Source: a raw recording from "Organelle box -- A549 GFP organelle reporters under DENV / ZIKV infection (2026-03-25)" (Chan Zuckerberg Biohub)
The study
Live A549 human lung adenocarcinoma cells, each well carrying one GFP-tagged organelle marker (NPM1, H2BC21, ACTB, SLC3A2 or G3BP1), were imaged in 3D every 6 hours on a spinning-disk confocal in four conditions: two uninfected replicate wells, dengue virus and Zika virus. The collection allows organelles and cell shape to be compared over time with and without infection.

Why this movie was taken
It is one field of an uninfected control well (B2), with no virus added, for comparison with the infected wells of the same marker. Left panel: GFP-tagged H2BC21, a histone marking chromatin, as a maximum projection that may not span the cells' whole depth. Right panel: label-free phase, one plane, reconstructed from brightfield, same field. Scale 0.353 µm per pixel. There are only 4 frames, at 0, 6, 12 and 18 h after the first, so cells can move, divide or detach unseen between them. Fluorescence is reduced in size and shown with fixed contrast and gamma 0.7; the brightest parts can saturate. Bleaching, drift and focus are not corrected. The field was not chosen for what it shows and may be uneventful.

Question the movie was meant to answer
Without virus, how do the number, position, shape and chromatin appearance of the nuclei, and the cells seen in phase, compare from frame to frame over 18 h?

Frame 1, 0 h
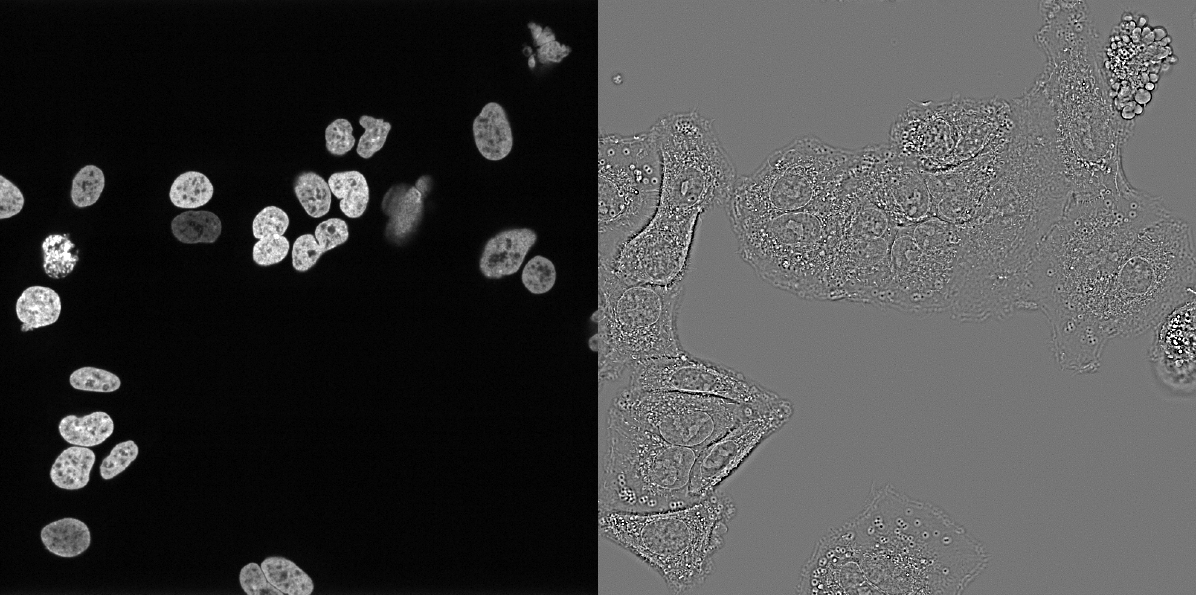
A549 cells are epithelial-like lung carcinoma cells that grow as flat, adherent islands. Here they carry GFP on H2BC21, a core histone built into nucleosomes, so the signal maps DNA packing. Interphase chromatin fills the nucleus but is sparse in nucleoli. It compacts in mitosis, and in a different way in cell death. With no virus added, this well sets the baseline of growth, movement, division and spontaneous death against which dengue and Zika wells can be judged.

The population is subconfluent, with cells over about half of the field, and mostly in interphase. About 27 nuclei, most with smooth outlines, have textured chromatin with dark holes, many probably nucleoli, and spread cells extend thin margins onto free substrate. Nuclei vary: one is much dimmer, probably carrying less tagged histone, another has a small protrusion, and several are lobed or pressed together. The touching pairs could be recent sisters, binucleate cells or single lobed nuclei.

One nucleus in the left-hand island has bright, ragged, clumped chromatin. Early mitosis is plausible, but its cell is not clearly rounded in phase, so death-related condensation remains possible. Near the top right, a retracted cell is covered in blebs up to about 5 µm across. Its nucleus is lumpy and segmented with small satellite bodies, but no brighter than neighbouring nuclei, so it lacks the dense chromatin balls typical of late apoptosis. Early apoptosis, stress or contractile blebbing could each explain it. A rounded, granular cell at the right edge may also be dying, or simply be poorly attached.

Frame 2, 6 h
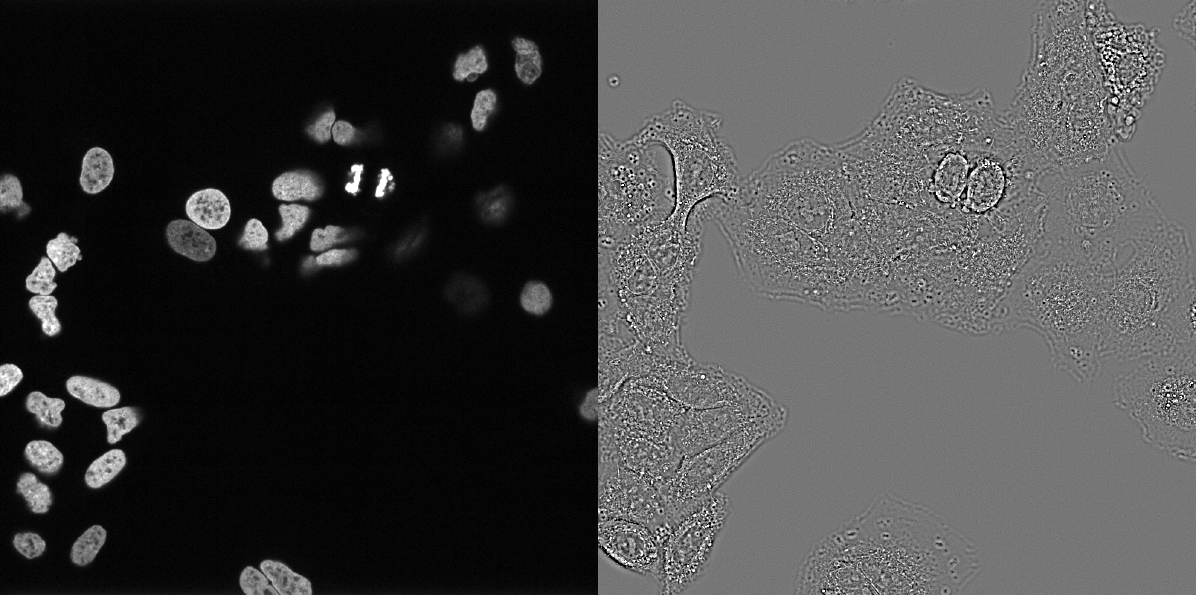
The uninfected cells are proliferating, with nuclei rising from about 27 to about 35, counting a few faint ones out of focus, though some may have moved in across the edges. In the central island one cell is in late anaphase or telophase: H2BC21 marks two compact, parallel plates, and phase shows two rounded daughters pinching apart. Spindle forces have separated the chromatids, and cytokinesis is under way.

Other divisions probably fell unseen between frames. Beside the top-right blebbed cell, one large nucleus (about 250 µm²) has given way to two of about 130 µm² with matching H2BC21 brightness. A round chromatin body 3 to 4 µm wide sits against one of them, possibly a micronucleus from that mitosis. At the foot of the lower-left island one angular cell is replaced by two compact ones with smaller nuclei, and two nuclei above them seem to have become four. On the left, the ragged nucleus and its smooth neighbour are replaced by three decondensed, lobed nuclei. At least one of the two probably divided, but which is unclear. The uppermost bears small chromatin buds. Many nuclei are more lobed, perhaps from mitotic exit or crowding. Several are blurred, so their fainter signal may reflect depth.

Apoptosis of the blebbed cell looks less likely. A flatter cell, still fringed by small blebs or vesicles, occupies its place with a coherent but dim nucleus, so partial recovery or replacement by a neighbour is possible. The right-edge cell appears spread. The touching pair at the bottom barely changed.

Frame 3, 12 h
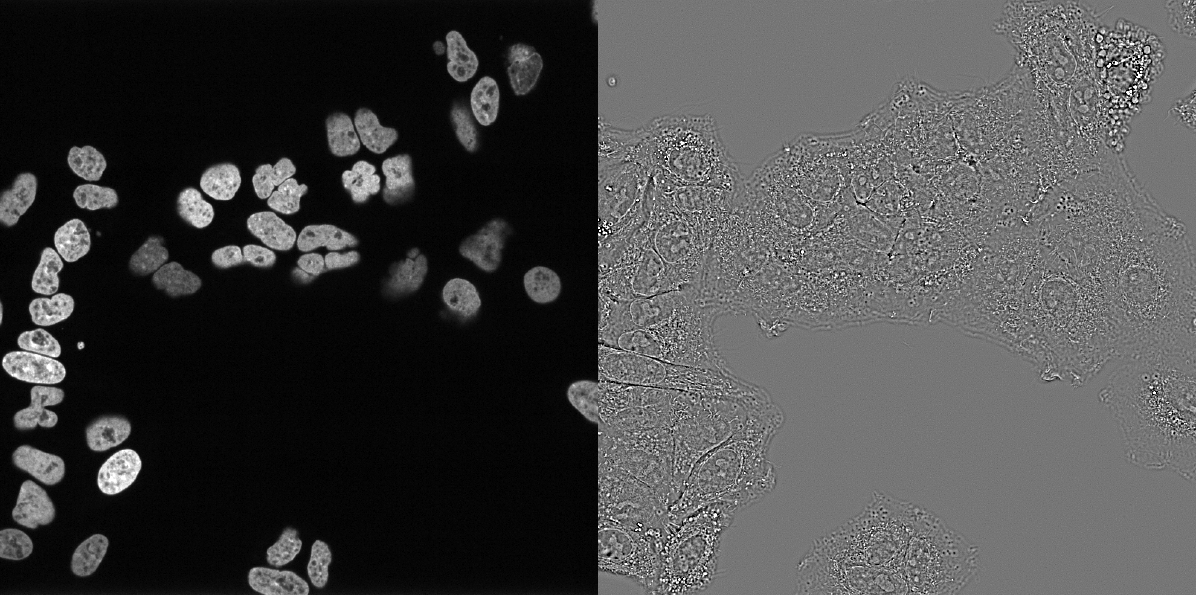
The cells are still proliferating: recognisable nuclei have risen from about 35 to the low or mid forties, though some may have moved in or come into focus. The anaphase plates have become two decondensed, lobed nuclei, so that cell finished mitosis and returned to interphase.

The touching bright and dim nuclei nearby are replaced by a bright pair and a dim pair. Both probably divided, each passing its own level of tagged H2BC21 to its daughters. No mitotic figure is visible now, so these divisions fell between frames. At the bottom, three nuclei lie where two touched. Persistent clefts in several nuclei may reflect recent mitotic exit or crowding.

Spreading cells have filled in below the narrow bridge that already linked the left and central islands, turning it into a broad junction, and cells now cover about three-fifths of the field.

The vesicle-rich cell at top right still carries bleb-like bodies, around a dim nucleus with a bright rim and a brighter cap. Its recovery is therefore incomplete, and lasting stress or slow death is plausible. The round chromatin body near its neighbour, about 4 µm wide, now lies clear of the lobed nucleus, which fits a micronucleus. Two smaller bodies, 1 to 2 µm wide, sit beside the left column. The upper one lies next to the place where a nucleus bore chromatin buds at 6 h, so it may be a micronucleus; the lower one could also be a death fragment.

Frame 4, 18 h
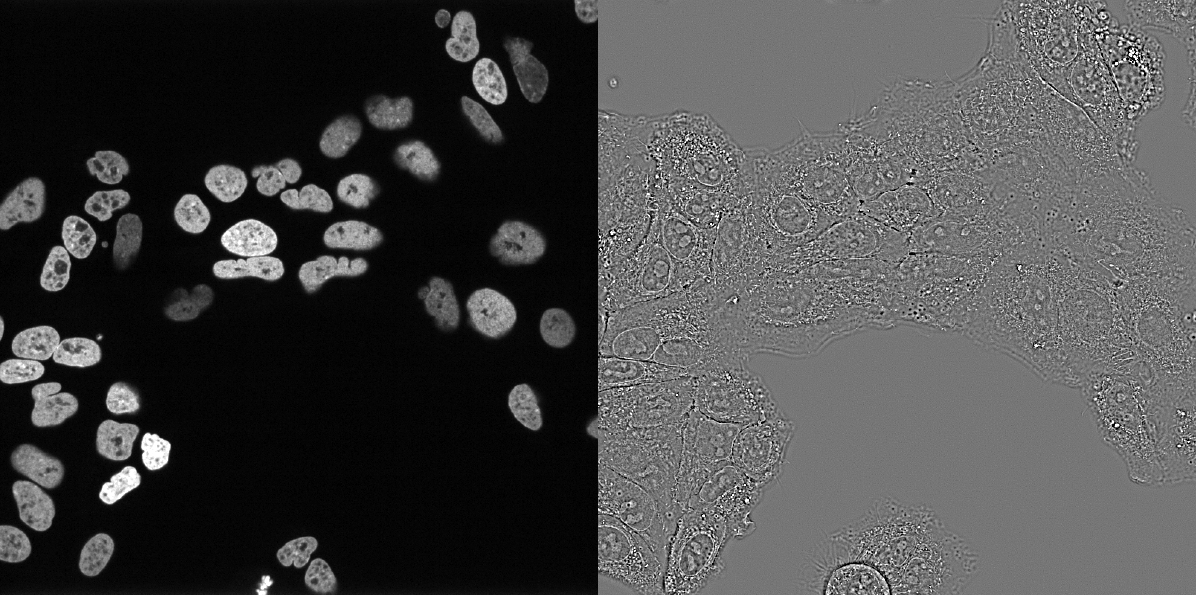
The uninfected cells are still cycling. The cell at the bottom edge has rounded up in phase, and its smooth 12 h nucleus is now a small, intensely bright H2BC21 clump, fitting mitosis before anaphase. In the lower-left island, the brightest nucleus has given way to two smaller, equally bright ones, probably new sisters with chromatin still compact.

The nuclear count stays near the mid-forties, but my 12 h count was probably inflated: two touching groups in the central island now look like single, deeply lobed nuclei. The likely successors of the post-anaphase sisters have become rounder, so their clefts seem to have been a passing feature of mitotic exit, whereas other central nuclei keep deep lobes. The dim sisters have moved apart. In four upper-left nuclei the largest chromatin-free hole has grown from about 2 to 5 µm² to about 6 to 17 µm², and total hole area has also risen. Growth of nucleoli as well as their merging probably contributes, as in cells advancing through interphase, although focus could add to it.

The cell at the right edge has joined the main sheet, and two nuclei now lie there, through division or entry from outside. The other right-hand cells were already part of that sheet. The top-right cell has fewer blebs but keeps a vesicle-rich fringe and the same dim, two-part nucleus, so it has persisted without breaking up. Lasting stress or non-lethal blebbing now fits better than the slow death I suggested.

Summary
These A549 cells grow as adherent sheets by spreading, migrating and dividing. H2BC21 packages their DNA, so its signal follows chromatin from the textured interphase state through mitotic compaction and back. At 0 h about 27 nuclei lay in islands joined by narrow contacts, and one ragged, condensed nucleus and its neighbour were later replaced by three decondensed ones, favouring mitosis without proving which cell divided. By 6 h a large top-right nucleus had become two matching smaller ones, several lower-left nuclei had probably divided, and one central cell was in late anaphase or telophase. By 12 h interphase nuclei occupied its place, and bright and dim parents had apparently each become pairs of matching brightness. The anaphase sisters were lobed at 12 h and probably rounder by 18 h. Cell cover grew from about 51% to 65% of the field as the left-central contact broadened and the right-edge cell joined the sheet. At 18 h one cell was rounded in mitosis and a compact, bright pair was probably newly divided. No cell death was confirmed.

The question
The movie answers partly. Without virus, nuclei rose from about 27 to about 35 at 6 h, the low or mid forties at 12 h and the mid-forties at 18 h. Division contributed, but entry across the edges, focus and lobed nuclei counted as pairs make the numbers approximate. Nuclei shifted within the islands as the sheets merged. Many became more lobed between 0 and 6 h, and some remained so at 18 h. Interphase chromatin stayed textured, with nucleolus-like holes that grew in several upper-left nuclei by 18 h. Phase shows healthy spreading, mitotic rounding at 6 and 18 h, and one persistently blebbed cell. Six-hour gaps prevent secure lineages, division rates or death rates, and one field cannot define the control range.

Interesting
1. The touching nuclei at the bottom, little changed from 0 to 6 h, may have belonged to separate cells. At 12 h one seems to have divided while the other stayed in interphase, and at 18 h a mitotic clump appeared where that one had been. Nuclei sharing cytoplasm usually enter mitosis together. Confidence is low to moderate, since the edge crops them and a nucleus could have entered from outside; a membrane marker with 10-minute imaging would test it.

2. A small, round H2BC21 body touches one of the top-right nuclei at 6 h, just after their apparent division, and lies beside the lobed nucleus at 12 and 18 h, about 4 and then 5 µm wide. It may be a micronucleus from a missegregated chromosome; tinier bodies lie beside the left column. Ruptured micronuclei can recruit the DNA sensor cGAS, but rupture alone is not sufficient (PMC9894866), and one reporter study found no resulting interferon response (PMC10837050). Such bodies in uninfected cells matter for infection comparisons. Confidence is moderate; lamin, centromere and cGAS staining, with full-depth stacks, would test it.

3. The top-right cell is retracted with large blebs at 0 h, then flatter with smaller blebs or vesicles and a dim, two-part nucleus through 18 h. A blebbed cell with a dim nucleus also persists for 18 h in a field of the other uninfected well, so this form need not mean infection or rapid death. Cells can recover even after apoptotic blebbing (PMC5655817), but no caspase signal was recorded here. Confidence is moderate that one cell persisted from 6 h, lower for 0 h; frequent imaging with a caspase reporter and annexin V, then ROCK inhibition, would distinguish the causes.

